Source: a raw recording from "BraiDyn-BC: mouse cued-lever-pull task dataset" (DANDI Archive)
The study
25 water-restricted, head-fixed mice learned over 15 sessions to pull a lever with the right forelimb within 1 s of a tone and hold it for water, during imaging of the dorsal cortex. Rest and anaesthetised sensory stimulation were also recorded.

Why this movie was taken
One of many sessions collected to link cortex-wide activity to movement and learning; this excerpt was not chosen for its content. Female VG1-GC#87 (VGluT1-Cre::Ai162, 98 days), training day 5. GCaMP6s in excitatory neurons reports population calcium through the intact skull, not single cells. Left panel: blue-excited fluorescence. Right: blue minus violet dF/F against each pixel's 25th percentile, -7.8% (black) to +26.0% (white), brighter = more active; some vessel signal remains. Olfactory bulbs top, visual cortex bottom, left hemisphere left. 199 frames, 0-59.4 s, 0.3 s each (9 raw frames averaged, blurring fast events); scale not recorded. Tones (0.2 s) with successful pulls: 3.9, 26.0, 36.8, 48.1 s; water: 4.1, 26.4, 37.4, 48.3 s. Longer pull bouts: 4.0-5.0, 26.3-30.1, 37.3-38.9, 48.3-49.8, 52.5-54.2 s; shorter pulls, many with licks, fall between tones (e.g. 8.5-9.3, 18.5-19.4 s). Longest licking: 36.9-41.3 s.

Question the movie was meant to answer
Does cortical activity change around tones, pulls, licking and water, and if so where, when, and alike in both hemispheres?

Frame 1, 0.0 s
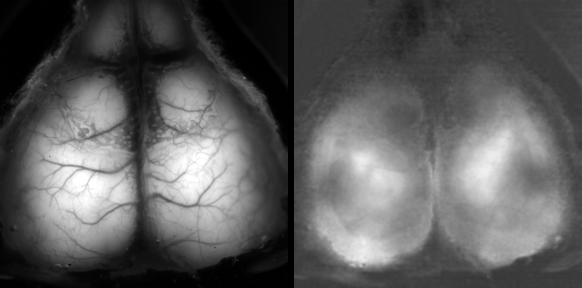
The dorsal cortex works as a set of linked maps: frontal motor areas help plan and drive limb and tongue movements, somatosensory areas behind and lateral to them receive touch and body-position signals through the thalamus, and visual cortex lies at the back. Callosal axons couple the hemispheres, so activity is often bilateral even though control of the right forelimb is mainly left-sided. When excitatory neurons fire, calcium enters and GCaMP6s brightens, decaying over roughly a second; each pixel pools many cell bodies, dendrites and axons. The experiment asks how this network responds as a thirsty, partly trained mouse hears a tone, pulls, licks and drinks.

The cortex is already active 3.9 s before the first tone. Calcium is high in a central patch of each hemisphere, probably limb and trunk somatosensory cortex with adjoining parietal cortex, and along the posterior edge, strongest in left visual cortex. Medial frontal cortex and a lateral patch on each side, possibly barrel cortex, are nearer their own quiet levels. The pattern is bilateral but not mirror-identical: the right central patch reaches farther forward and laterally. Ongoing arousal, posture or small movements could produce this state; one frame cannot distinguish them.

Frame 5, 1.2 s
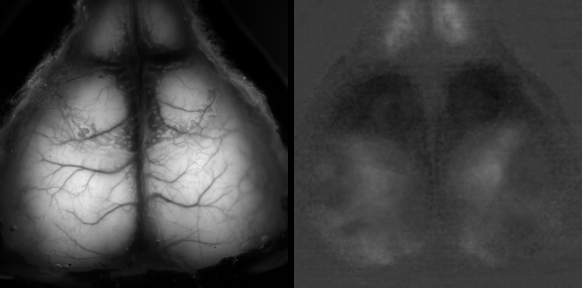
The cortex is settling out of its active state well before the first tone, so this change is not cue-driven. Calcium falls in both hemispheres within 1.2 s: lateral and posterior visual regions lose much of their signal early, while the central, probably somatosensory-parietal, patches fade more gradually and remain the most active cortex. This pace fits reduced firing followed by calcium clearance and slow GCaMP6s decay. Frontal motor cortex drops below its own quiet reference on both sides by 1.2 s, perhaps as arousal or a small movement subsides; no behavioural event listed here identifies the cause.

The olfactory bulbs do the opposite. The right bulb rises by 0.3 s, and the left follows until both are clearly active. Mitral and tufted cells, the bulb's excitatory output neurons, probably contribute, driven by a change in sniffing or an odour, though residual blood signal could add to it. The opposite direction in the bulbs argues against uniform dimming.

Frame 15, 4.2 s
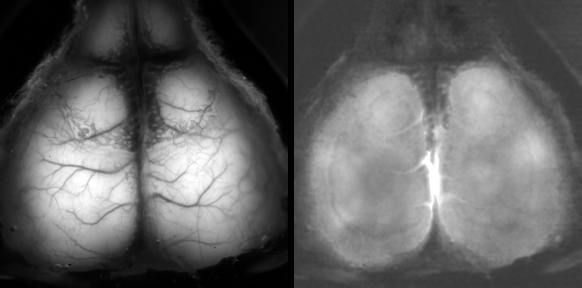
The cortex goes quiet, then re-engages before the tone and becomes broadly active around it. By 1.8 s calcium is below reference over most of both hemispheres. Frontal motor cortex recovers first, at 2.1 s, and is strongly active on both sides by 2.7 s, followed by lateral patches that are probably barrel or orofacial somatosensory cortex, stronger on the right by 3.6 s. No pull or lick is recorded before 4.0 s and body movement is well below the session average, so whisking, arousal or preparation could drive this; the 3.9 s tone cannot. Visual cortex is suppressed at 3.3-3.6 s, and the olfactory bulbs have dropped below reference.

By 4.2 s nearly all dorsal cortex has risen, visual cortex included. Tone, pull, first lick and water fall within 0.2 s, so their contributions cannot be separated, but movement and arousal probably recruit much of it. No clear left forelimb advantage appears. The intense midline signal follows the sagittal sinus and its veins, which brighten about fourfold more than the cortex in the uncorrected fluorescence, so it reflects blood or brain movement; it may add a little to the posterior rise.

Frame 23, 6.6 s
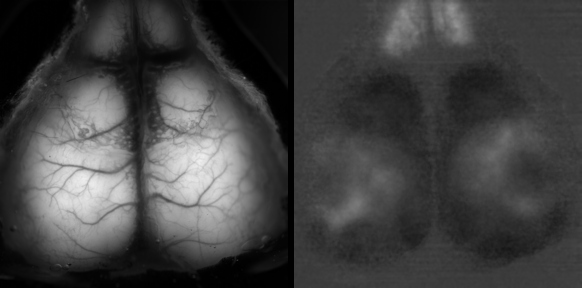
The cortex leaves its broad movement state from front to back, and a somatosensory-parietal network outlasts the pull. Left medial frontal cortex is already falling at 4.5 s, while the lever is still held, so frontal drive appears greatest around pull onset. By 5.1 s, just after release, frontal cortex on both sides is near reference, while the central patches and a posterolateral strip, perhaps higher visual or auditory cortex, remain active to about 6.0 s. Licking continues to 5.8 s and body movement is twice the session average, so limb and body feedback during drinking probably sustains much of this, with slow GCaMP6s decay. The enclosed lateral area, probably barrel cortex, stays quieter, possibly because whisking has eased; the earlier lateral patch lay slightly ahead of it, so may be orofacial.

By 6.6 s frontal and visual cortex are below reference, and central activity has faded. Both hemispheres follow this course, though the strip is stronger on the left. The olfactory bulbs rise by 5.1 s, during licking, as frontal cortex falls, and stay bright past its end, suggesting a change in breathing or arousal.

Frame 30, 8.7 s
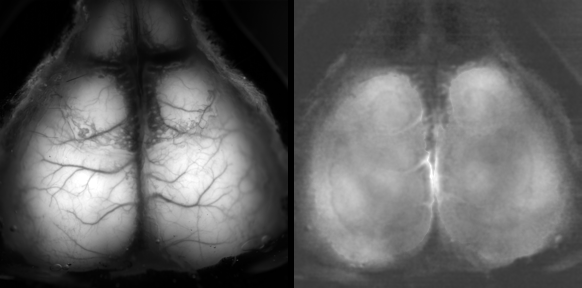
The cortex repeats its quiet-then-active sequence with no tone or water, which strengthens the earlier view that movement and arousal can recruit most of it. By 7.2 s nearly all dorsal cortex is far below reference. At 7.8 s frontal motor cortex has risen on both sides, with medial and visual areas recovering too, while the central somatosensory-parietal patches stay suppressed. Frontal activity is strongest at 8.1 s, before the uncued pull at 8.5 s and first lick at 8.6 s, so feedback from neither can have started it; preparation, whisking or rising arousal could.

Around pull onset, at 8.4 s, frontal calcium is already declining as lateral, probably barrel, cortex strengthens and the central patches fill in, consistent with sensory feedback joining late. Both hemispheres follow this order, again without a clear left advantage. The olfactory bulbs fall as the cortex rises. Signal in the midline sinus and its veins returns at 8.7 s during the pull and licks, again pointing to blood or brain movement.

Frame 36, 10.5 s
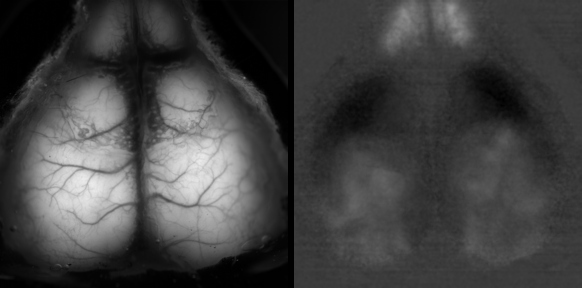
The cortex repeats its front-to-back exit from the movement state, and this time the central network gains activity after the pull instead of merely fading. Frontal calcium keeps falling during the pull (8.5-9.3 s), while distinct foci emerge in the central patches, probably limb and trunk somatosensory cortex. These dim slightly by 9.6 s, then brighten on both sides at 9.9 s, after release and after the last lick at 9.6 s. GCaMP6s decay alone cannot explain that; limb return or a posture change could. The midline venous signal, strongest at 9.0 s, has gone by 9.9 s, so it does not account for this rise.

By 10.2 s lateral frontal cortex is below reference, and by 10.5 s both sides are deeply suppressed as the central patches fade. Pulling and licking have both stopped, so motor drive has probably ceased; the blood-sensitive signal barely changes here, so the dip mainly reflects less firing. The olfactory bulbs rise from 9.3 s to a strong signal by 9.9-10.2 s, a third instance of bulb activity accompanying cortical withdrawal, here without water.

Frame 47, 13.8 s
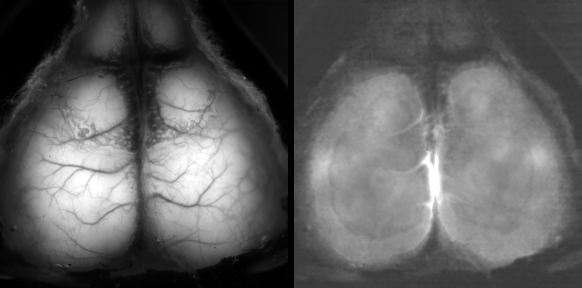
The cortex runs through two quiet-to-active cycles about 2 s apart with no tone or water, each tied to a short uncued pull with licking (pull 11.4, lick 11.6 s; licks 13.5-14.0, pull 13.6-13.9 s). Suppression spreads until most of both hemispheres is far below reference at 11.1 s, sparing the posterior visual edge. Frontal cortex is still at or below reference at 11.4 s, so no frontal lead precedes this pull; the whole cortex is active by 11.7 s, then fades through 12.0-12.6 s, with small central, probably somatosensory, foci lasting longest.

The second rise repeats the earlier order: frontal motor cortex rises on both sides at 12.9 s, about 0.6 s before the first lick, and is still active at 13.2 s while central and visual areas are suppressed; by 13.8 s everything has joined, with lateral, probably barrel, patches standing out. Preparation or whisking could drive this lead. The olfactory bulbs weaken by 11.4 s and fall below reference by 13.2 s.

The sinus signal vanishes between 11.7 and 12.0 s and is intense again at 13.8 s, flaring with each lick and pull, so movement may add slightly to both cortex-wide peaks; the regional order is better evidence of neural activity.

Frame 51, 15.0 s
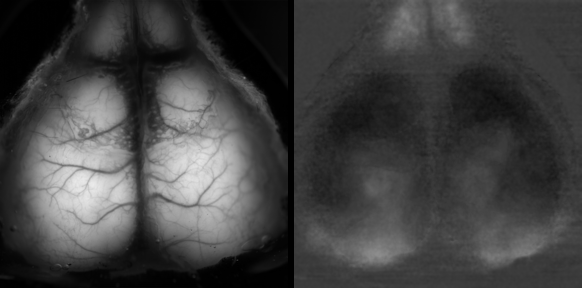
The cortex leaves its broad active state in stages again, with the somatosensory network engaging as frontal motor cortex withdraws. At 14.1 s, just after the uncued pull and licks end (13.9-14.0 s), the left medial frontal area is already dimming while the central patches brighten on both sides. They stand out most at 14.4 s, when the right one extends forward and laterally, possibly into forelimb cortex. Because the midline venous signal is fading meanwhile, the central rise is probably neural, perhaps feedback from limb return or a posture change; no tone or water occurs here.

By 14.7 s frontal cortex is below reference and the central patches have dropped sharply. The blood-sensitive signal changes little over this step, so reduced firing and calcium clearance explain most of the drop. At 15.0 s frontal and lateral suppression deepens, more on the right, while posterior visual cortex stays active bilaterally, more strongly than at 11.1 s, suggesting partly separate drive.

The olfactory bulbs rise clearly by 14.4 s, before the deep cortical dip, so their activity tracks the start of withdrawal rather than following full suppression.

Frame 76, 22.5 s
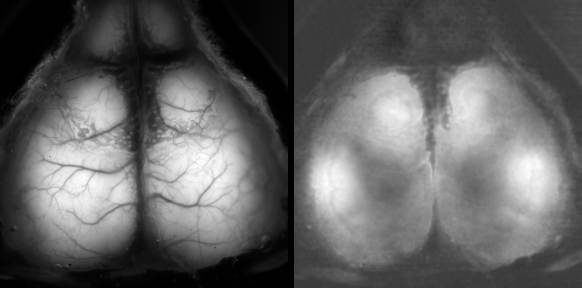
The cortex moves from a somatosensory-parietal and visual state, through an uncued pull, into a different state led by frontal and lateral areas. The central patches rise again from 15.3 s, around a lick and very brief pull at 15.8-15.9 s; at 16.2 s they and posterior visual cortex, strongest on the left, are active while frontal cortex is quiet, much like the opening. By 17.4 s frontolateral cortex is below reference on both sides. Frontal cortex then rises ahead of the rest at 17.7-18.3 s, before the licks and pull of 18.4-19.5 s, while visual cortex is suppressed. Nearly all areas are up at 18.6 s, as the sinus signal flares, and by 20.1 s most are near or below reference.

The next rise resolves regionally. At 21.3 s the frontal and lateral rim is active while the central patches stay near or below reference; by 22.5 s medial frontal and lateral, probably barrel, foci are very strong bilaterally, with only weak midline signal. Body movement averages a tenth of normal at 20-22 s, and a brief pull and lick come only at 22.5 s, so gross movement did not build this state; whisking or alert preparation could.

The bulbs are bright at 16.2 s but weak at 17.4 s, so they do not simply mirror cortical withdrawal.

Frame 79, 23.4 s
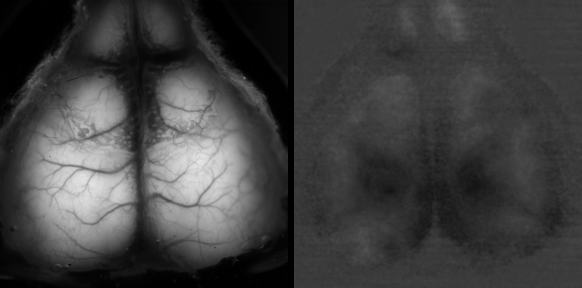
The cortex withdraws from the frontal and lateral state within 0.9 s, 2.6 s before the next tone, but not in the earlier front-to-back order. Medial frontal and probable barrel foci lose much of their signal by 22.8 s, after the brief pull and lick at 22.5 s, consistent with whisking or orofacial drive ending, while posterior visual cortex holds its level or gains slightly. All areas then fade together. By 23.4 s the central, probably limb and trunk somatosensory, patches are lowest, below reference on both sides, while frontal cortex remains slightly above it.

My earlier front-to-back exit is therefore not a fixed rule: the central patches are recruited only weakly and show no late activity, so so brief a pull, with little body movement, need not engage them strongly. The blood-sensitive signal falls slightly in the fading foci and is already subtracted, so it does not create the drop; reduced firing and GCaMP6s decay probably do.

The olfactory bulbs rise by 22.8 s, the right more strongly, while the cortex is still well above reference. Their activity again accompanies the start of withdrawal, perhaps through changed sniffing, though 17.4 s showed the link is not obligatory.

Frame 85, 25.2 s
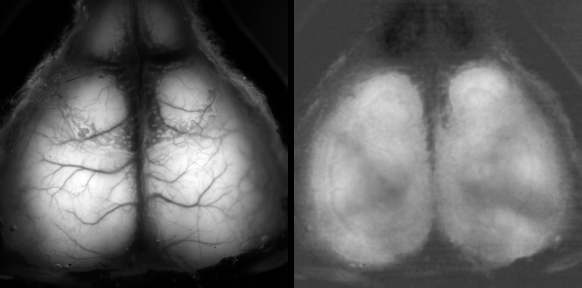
The cortex goes from quiet to broadly active in two waves, ending 0.8 s before the tone, so the cue cannot be the cause. At 23.7 s frontal motor cortex and the anterolateral rim activate on both sides while visual cortex drops. No lick or pull is recorded between 22.5 and 26.2 s, so this is perhaps whisking or a motor plan that is not executed. The wave is already fading at 24.0 s, when the central, probably limb and trunk somatosensory, patches reach their deepest suppression, more extensive on the right.

The second wave starts elsewhere. At 24.3 s a medial strip, perhaps secondary motor cortex, rises with posterior visual and probable barrel areas; frontal cortex strengthens again at 24.6 s, and the central patches fill in last, by 24.9-25.2 s. Body movement averages only a fifth of normal here, so rising arousal, whisking or anticipation is likelier than limb movement.

The midline sinus stays comparatively dark at 25.2 s, so near-global cortical activation need not come with the venous signal seen at pulls and licks. The olfactory bulbs fall below reference by 24.3 s, as the second wave begins.

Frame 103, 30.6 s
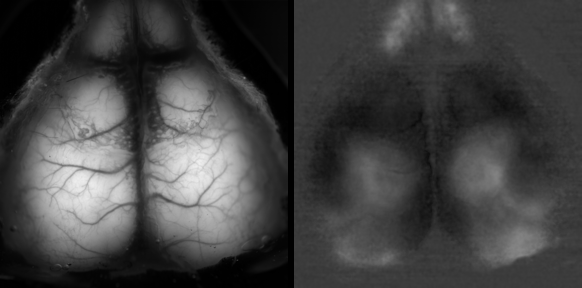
The somatosensory network dominates the long cued pull, while the broad activation before the tone has largely faded by 26.1 s. No clear rise follows the tone itself; the cortex brightens at 26.4 s, once licking (from 26.2 s), the pull (from 26.3 s) and water have come. During the pull, at 27.0 s, strong foci fill the central patches on both sides, probably forelimb, hindlimb or trunk cortex, while a medial frontal area stays quiet. Sustained limb load and bracing could drive this, with licking to 28.6 s. The midline venous signal is intense then but weak by 27.9 s, when the patches remain bright, which favours a neural source.

The right patch becomes stronger, most clearly at 28.8 s. This is opposite to a simple right-forelimb map, so left-limb support or whole-body posture may contribute. By 29.7 s the patches weaken, active cortex rings the quiet, probably barrel, area, and small frontal foci appear bilaterally. After release, at 30.6 s, frontal and lateral cortex are suppressed; weak central and posterior visual activity remains.

The bulbs are bright by 27.9 s, during pulling and licking, so their rise does not require movement to end.

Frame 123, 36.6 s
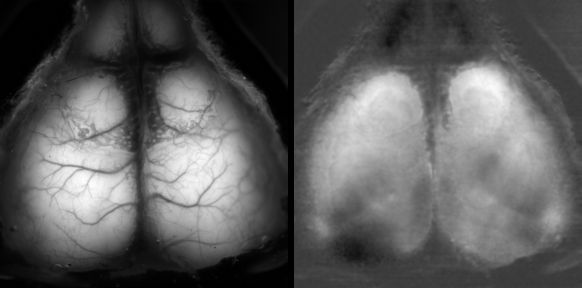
Frontal motor cortex takes over from the somatosensory network, and the animal enters the third cued trial with that frontal state already running. At 31.5 s, with a brief uncued pull, frontal cortex and probable barrel areas, stronger on the left, have risen from suppression while the central patches are below reference. By 32.7 s anterolateral activity is strong on both sides and posterior visual cortex is below reference. The central patches join by 33.6 s with bright lateral foci, probably limb or trunk feedback from the uncued pull at 33.1-33.4 s, and most activity has eased by 34.8 s.

Frontal and lateral cortex are strong again from 35.1-35.7 s, about 1 s before the tone, with central patches lagging; by 36.6 s they have partly filled in. No pull or lick is recorded between 33.4 and 36.8 s, so anticipation, arousal or whisking could drive this, and the tone did not start it. The midline sinus stays mostly dark, favouring a neural source. Left posterior visual cortex is suppressed while the right is active, a clear hemispheric difference. The olfactory bulbs are below reference on the left, as in earlier frontal states.

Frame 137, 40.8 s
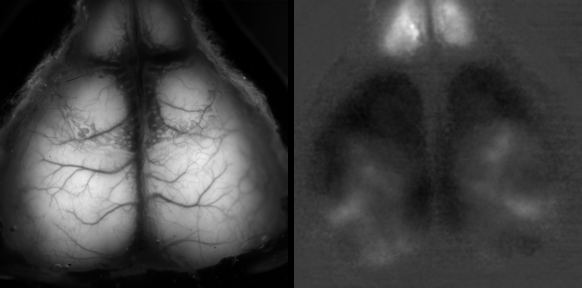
The somatosensory network again outlasts frontal motor cortex on a cued trial, and here it persists through drinking. Around pull onset, at 37.2 s, nearly all cortex is active, with the strongest foci in the posteromedial central patches, perhaps hindlimb or trunk cortex. By 38.1 s, mid-pull, frontal calcium has dropped and the strongest foci lie farther forward and laterally on both sides, possibly forelimb cortex, so body bracing may give way to limb load.

After release at 38.9 s, the central patches and posterolateral strips stay active to 40.2 s, when the right forward focus is stronger. That is too long for GCaMP6s decay alone; posture, licking-related feedback and a brief pull at 40.1 s could sustain it. By 40.8 s these areas have faded, the venous signal is gone and frontal cortex is suppressed.

Licking continues to 41.3 s although frontal calcium has been near or below its quiet level since about 39 s, so sustained licking does not need strong frontal activity; brainstem circuits, which can generate lapping without higher input (PMC8563905), may carry it. The olfactory bulbs rise by 38.1 s and strengthen throughout drinking, to about 18% above reference at 39.9-40.5 s, perhaps through altered sniffing.

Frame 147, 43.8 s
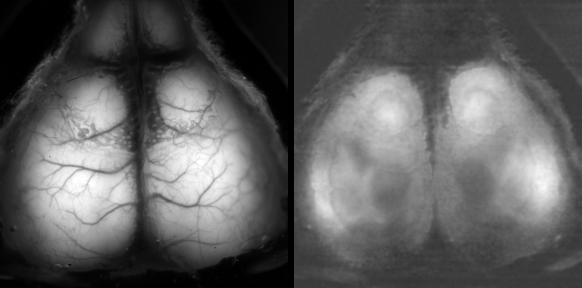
The cortex leaves drinking through a brief re-engagement, deep suppression and then a frontal and lateral state, 4.3 s before the next tone. As the long lick bout ends, at 41.4 s, the central, probably limb and trunk somatosensory, patches and posterolateral strips brighten on both sides, just after a brief uncued pull at 41.1 s, so limb feedback is a likely cause. By 42.3 s both hemispheres are far below reference, visual cortex included. The blood-sensitive signal is nearly flat through this fall, so it mainly reflects reduced firing and calcium clearance.

Recovery falters: at 43.2 s anterolateral cortex is suppressed while a small left central focus persists. By 43.8 s medial frontal and probable barrel areas are very active on both sides, the lateral zone broader on the right, while central patches lag. The dark sinus favours a neural source, resembling 22.5 s; with a lick at 44.0 s and pull at 44.2 s still to come, preparation, whisking or rising arousal could drive it. The olfactory bulbs stay bright past licking, to about 42.0 s, then fade before this state.

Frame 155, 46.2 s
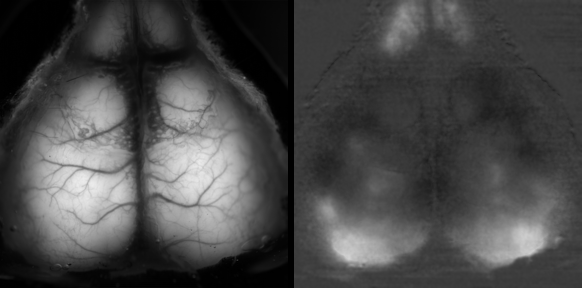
The cortex hands activity from a frontal and lateral state to the somatosensory network and then to visual cortex, all before the next tone. At 44.1 s, with licks (44.0-44.3 s) and a brief uncued pull (44.2 s), nearly everything is active and the central, probably limb and trunk somatosensory, patches fill in; midline venous signal is intense and may inflate the posterior part of this peak. By 44.7 s frontal and probable barrel activity has collapsed, while the central patches persist and even gain to 45.3 s with little venous signal, which favours a neural source such as limb or postural feedback. The left patch has a compact, strong focus; the right is more elongated, reaching forward and laterally.

Visual cortex strengthens on both sides at 45.3-45.6 s and holds at 45.9 s as the central patches fade, so this is new activity rather than leftover GCaMP6s decay. Eye movement, visual input or a quieter internal state could drive it. By 46.2 s frontolateral cortex is only slightly below reference, a little more on the right, while visual cortex stays strongly active, strengthening the case at 15.0 s for partly separate drive. The olfactory bulbs are bright from 44.7 s, again as frontal cortex withdraws.

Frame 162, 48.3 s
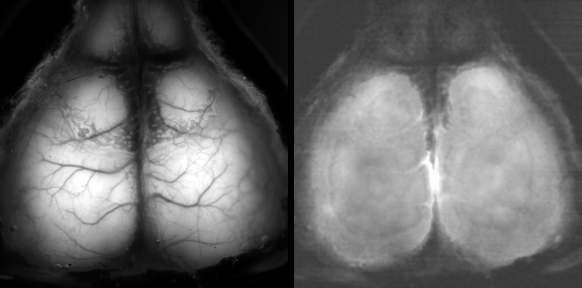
The cortex again reaches a cued trial already engaged, after a two-wave ramp much like the one at 23.7-25.2 s. Frontal motor cortex rises briefly on both sides at 46.5 s as visual activity fades. By 46.8 s it has slipped back, and the central and lateral, probably somatosensory, areas are deeply suppressed, farther forward on the right, while a medial strip is spared.

By 47.4 s frontal, medial and probable barrel areas are active bilaterally, and right visual cortex is stronger than left. The central patches still lag at 47.7 s. Anterolateral cortex strengthens further by 48.0 s, with no pull or lick since 44.3 s and little body movement, so arousal, whisking or anticipation is likelier than the cue.

At 48.3 s, with licks, pull and water, the central patches fill in, consistent with limb feedback. The midline venous signal flares only now, so movement-linked blood or brain shift may add slightly to this last step but not to the earlier ramp. The bulbs quiet during the ramp, as before.

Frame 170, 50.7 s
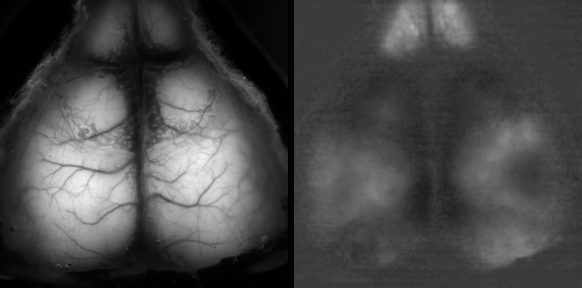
The somatosensory network again takes over from frontal motor cortex during a held pull, and this time the left side leads. At 48.6 s medial frontal calcium is already dipping while the central patches emerge. By 49.2 s, mid-pull, they dominate around the quiet, probably barrel, area, strengthening as the venous signal fades, which favours a neural source. A compact left focus, perhaps hindlimb or trunk cortex, stays brightest to 49.8 s. That suits load from a right-sided pull, unlike the right bias at 28.8 s, so posture probably varies between trials.

Small frontal foci appear on both sides at 49.5 s, late in the pull as at 29.7 s, perhaps preparing release; licking has been running since 48.2 s and stops at 49.7 s, so they do not mark its start. After release the balance reverses: by 50.7 s frontal and medial posterior, possibly retrosplenial, cortex are at or slightly below reference, while right forward somatosensory and visual areas outlast their left counterparts. Limb return or a postural shift could explain this. The olfactory bulbs are bright from 49.2 s, before release.

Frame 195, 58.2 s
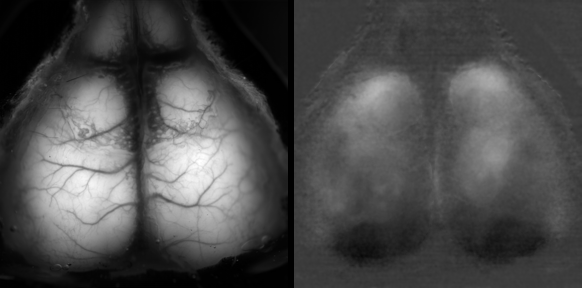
A long pull with licking but no tone or water recruits the same somatosensory network as the cued pulls, so movement or posture is sufficient and reward is not needed. At 51.9 s, before the pull (52.5-54.2 s), medial frontal cortex is active on both sides while the central patches are below reference and visual cortex is deeply suppressed. Mid-pull, at 53.1 s, the central patches lead. They are strongest around release, at 54.0-54.3 s, with the posterolateral strips, while frontal cortex is near reference. The venous signal has faded by then, favouring sustained limb or body feedback. The bulbs are bright, again with frontal withdrawal.

A broader rise at 55.8 s comes with an uncued pull and licks (55.5-56.0 s) and intense venous signal, so part is probably blood or brain movement. After a dip by 57.3 s, a brief pull without licking at 57.6 s coincides with strong medial frontal and probable barrel activity on both sides, while central and visual cortex lag. At 58.2 s anterior frontal cortex is strong bilaterally and visual cortex suppressed, but only the right central patch is strongly active. Left-limb movement or asymmetric posture could explain this; central lag in frontal states is therefore not always bilateral.

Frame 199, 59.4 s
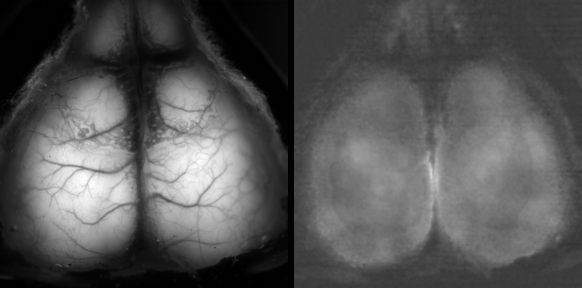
The cortex moves from a frontal motor state to a more even, bilateral one, with no tone or water. Frontal activity strengthens on both sides at 58.5 s, as an unrewarded lick bout begins (58.6-59.2 s) with no pull, while visual cortex recovers from suppression. The midline venous signal flares at the same moment, so blood or brain movement probably adds to the posterior part of that jump.

Frontal activity then falls sharply between 58.8 and 59.1 s, while licking still continues, as it did during drinking at 39-41 s. By 59.4 s most cortex has risen again and the left central, probably forelimb or trunk somatosensory, patch has joined the right, so the earlier right bias was temporary. Orofacial or limb feedback could explain this, but the venous signal stays raised, so the regional shift is better evidence than the overall rise. The olfactory bulbs stay near reference despite the frontal withdrawal.

Over the minute, tones and water coincide with pulls and licks but are not needed for these changes; uncued pulls and licks bring the same sequence. Changes are mostly bilateral, with shifting asymmetries and no consistent left advantage.

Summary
The dorsal cortex works as linked maps: frontal areas help drive movement, somatosensory areas receive touch and limb feedback, and GCaMP6s reports their pooled excitatory activity with a lag. Here the cortex moved repeatedly between quiet, frontal-lateral, broad and somatosensory states, often within 1-3 s. It began with active central, probably limb and trunk somatosensory, patches (0.0 s). Frontal motor cortex often rose first (2.7, 8.1, 12.9, 18.3 s), with the central patches joining later and outlasting it (5.1-6.0, 14.4 s). Held pulls showed this persistence best (27.0-28.8, 38.1-40.2, 49.2-49.8, 53.1-54.3 s). Frontolateral suppression often followed (10.5, 30.9, 42.3 s). The order was not fixed: no frontal lead preceded the pull at 11.4 s, and at 22.5 and 43.8 s frontal and probable barrel cortex were strong while the central patches lagged. The cortex was already engaged before all four tones (3.6, 25.2, 36.6, 48.0 s), with no pull or lick just before. The movie ended with frontal withdrawal and a more even bilateral state (59.4 s).

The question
Partly. Cortical activity changes around pulls and licking, in a loose order: averaged over all pulls, frontal calcium is highest about 0.6 s before (a weak link), and the central patches about 0.3 s after. Central activity follows body movement closely over 2 s periods (correlation 0.89, against 0.13 for frontal cortex), and this central link recurs in this mouse at rest (0.67), on day 15 (0.76) and in another mouse (0.82). Frontal and lateral states instead often arise when the body is still (20-22, 24-26, 46-48 s). The same sequence accompanies uncued pulls without water (8.1-9.9, 53.1-54.3 s). Activity is mostly bilateral, with asymmetries that switch sides (right at 28.8 s, left at 49.5 s) and no consistent left advantage. The 26.0 s tone brought no clear rise before licking and pulling began, but tone, water and licking effects otherwise overlap movement and cannot be separated. Frontal calcium stayed near its quiet level through long licking (39-40.5 s). Midline venous signal flares with licks and pulls, so whole-cortex peaks are less reliable than regional differences. Four trials from one mouse cannot show learning.

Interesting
1. The olfactory bulbs brighten about 1.2 s after licking (correlation 0.78), often as frontal cortex withdraws (10.5, 14.4, 40.8 s), and go quiet when it engages (25.2 s). Drinking is not required: at rest without licks, this mouse's bulbs still follow body movement (0.69). The swings are present before blood correction, so subtraction does not create them. Sniffing is a plausible link, since it predicts bulb output in awake mice (PMC3610170), but respiration is not reported here, and 17.4 and 59.1 s are exceptions to the frontal pattern. Record respiration and pupil, with a GFP control.

2. Somatosensory activity outlasts frontal activity in held pulls, and its focus shifts between positions and hemispheres (28.8, 38.1, 49.5 s). Bracing by different limbs could explain this; I am moderately sure of the shift, less of the cause. Track all limbs and lever force, and map limb areas in the same mouse by stimulating each limb under anaesthesia.

3. Visual cortex stays active during frontolateral suppression (15.0 s) or strengthens as frontal and central cortex quieten (45.6-46.2 s), suggesting a quieter, visually or internally driven state. The dissociation is fairly clear, its cause uncertain. Track eyes and whiskers, and compare darkness with light.

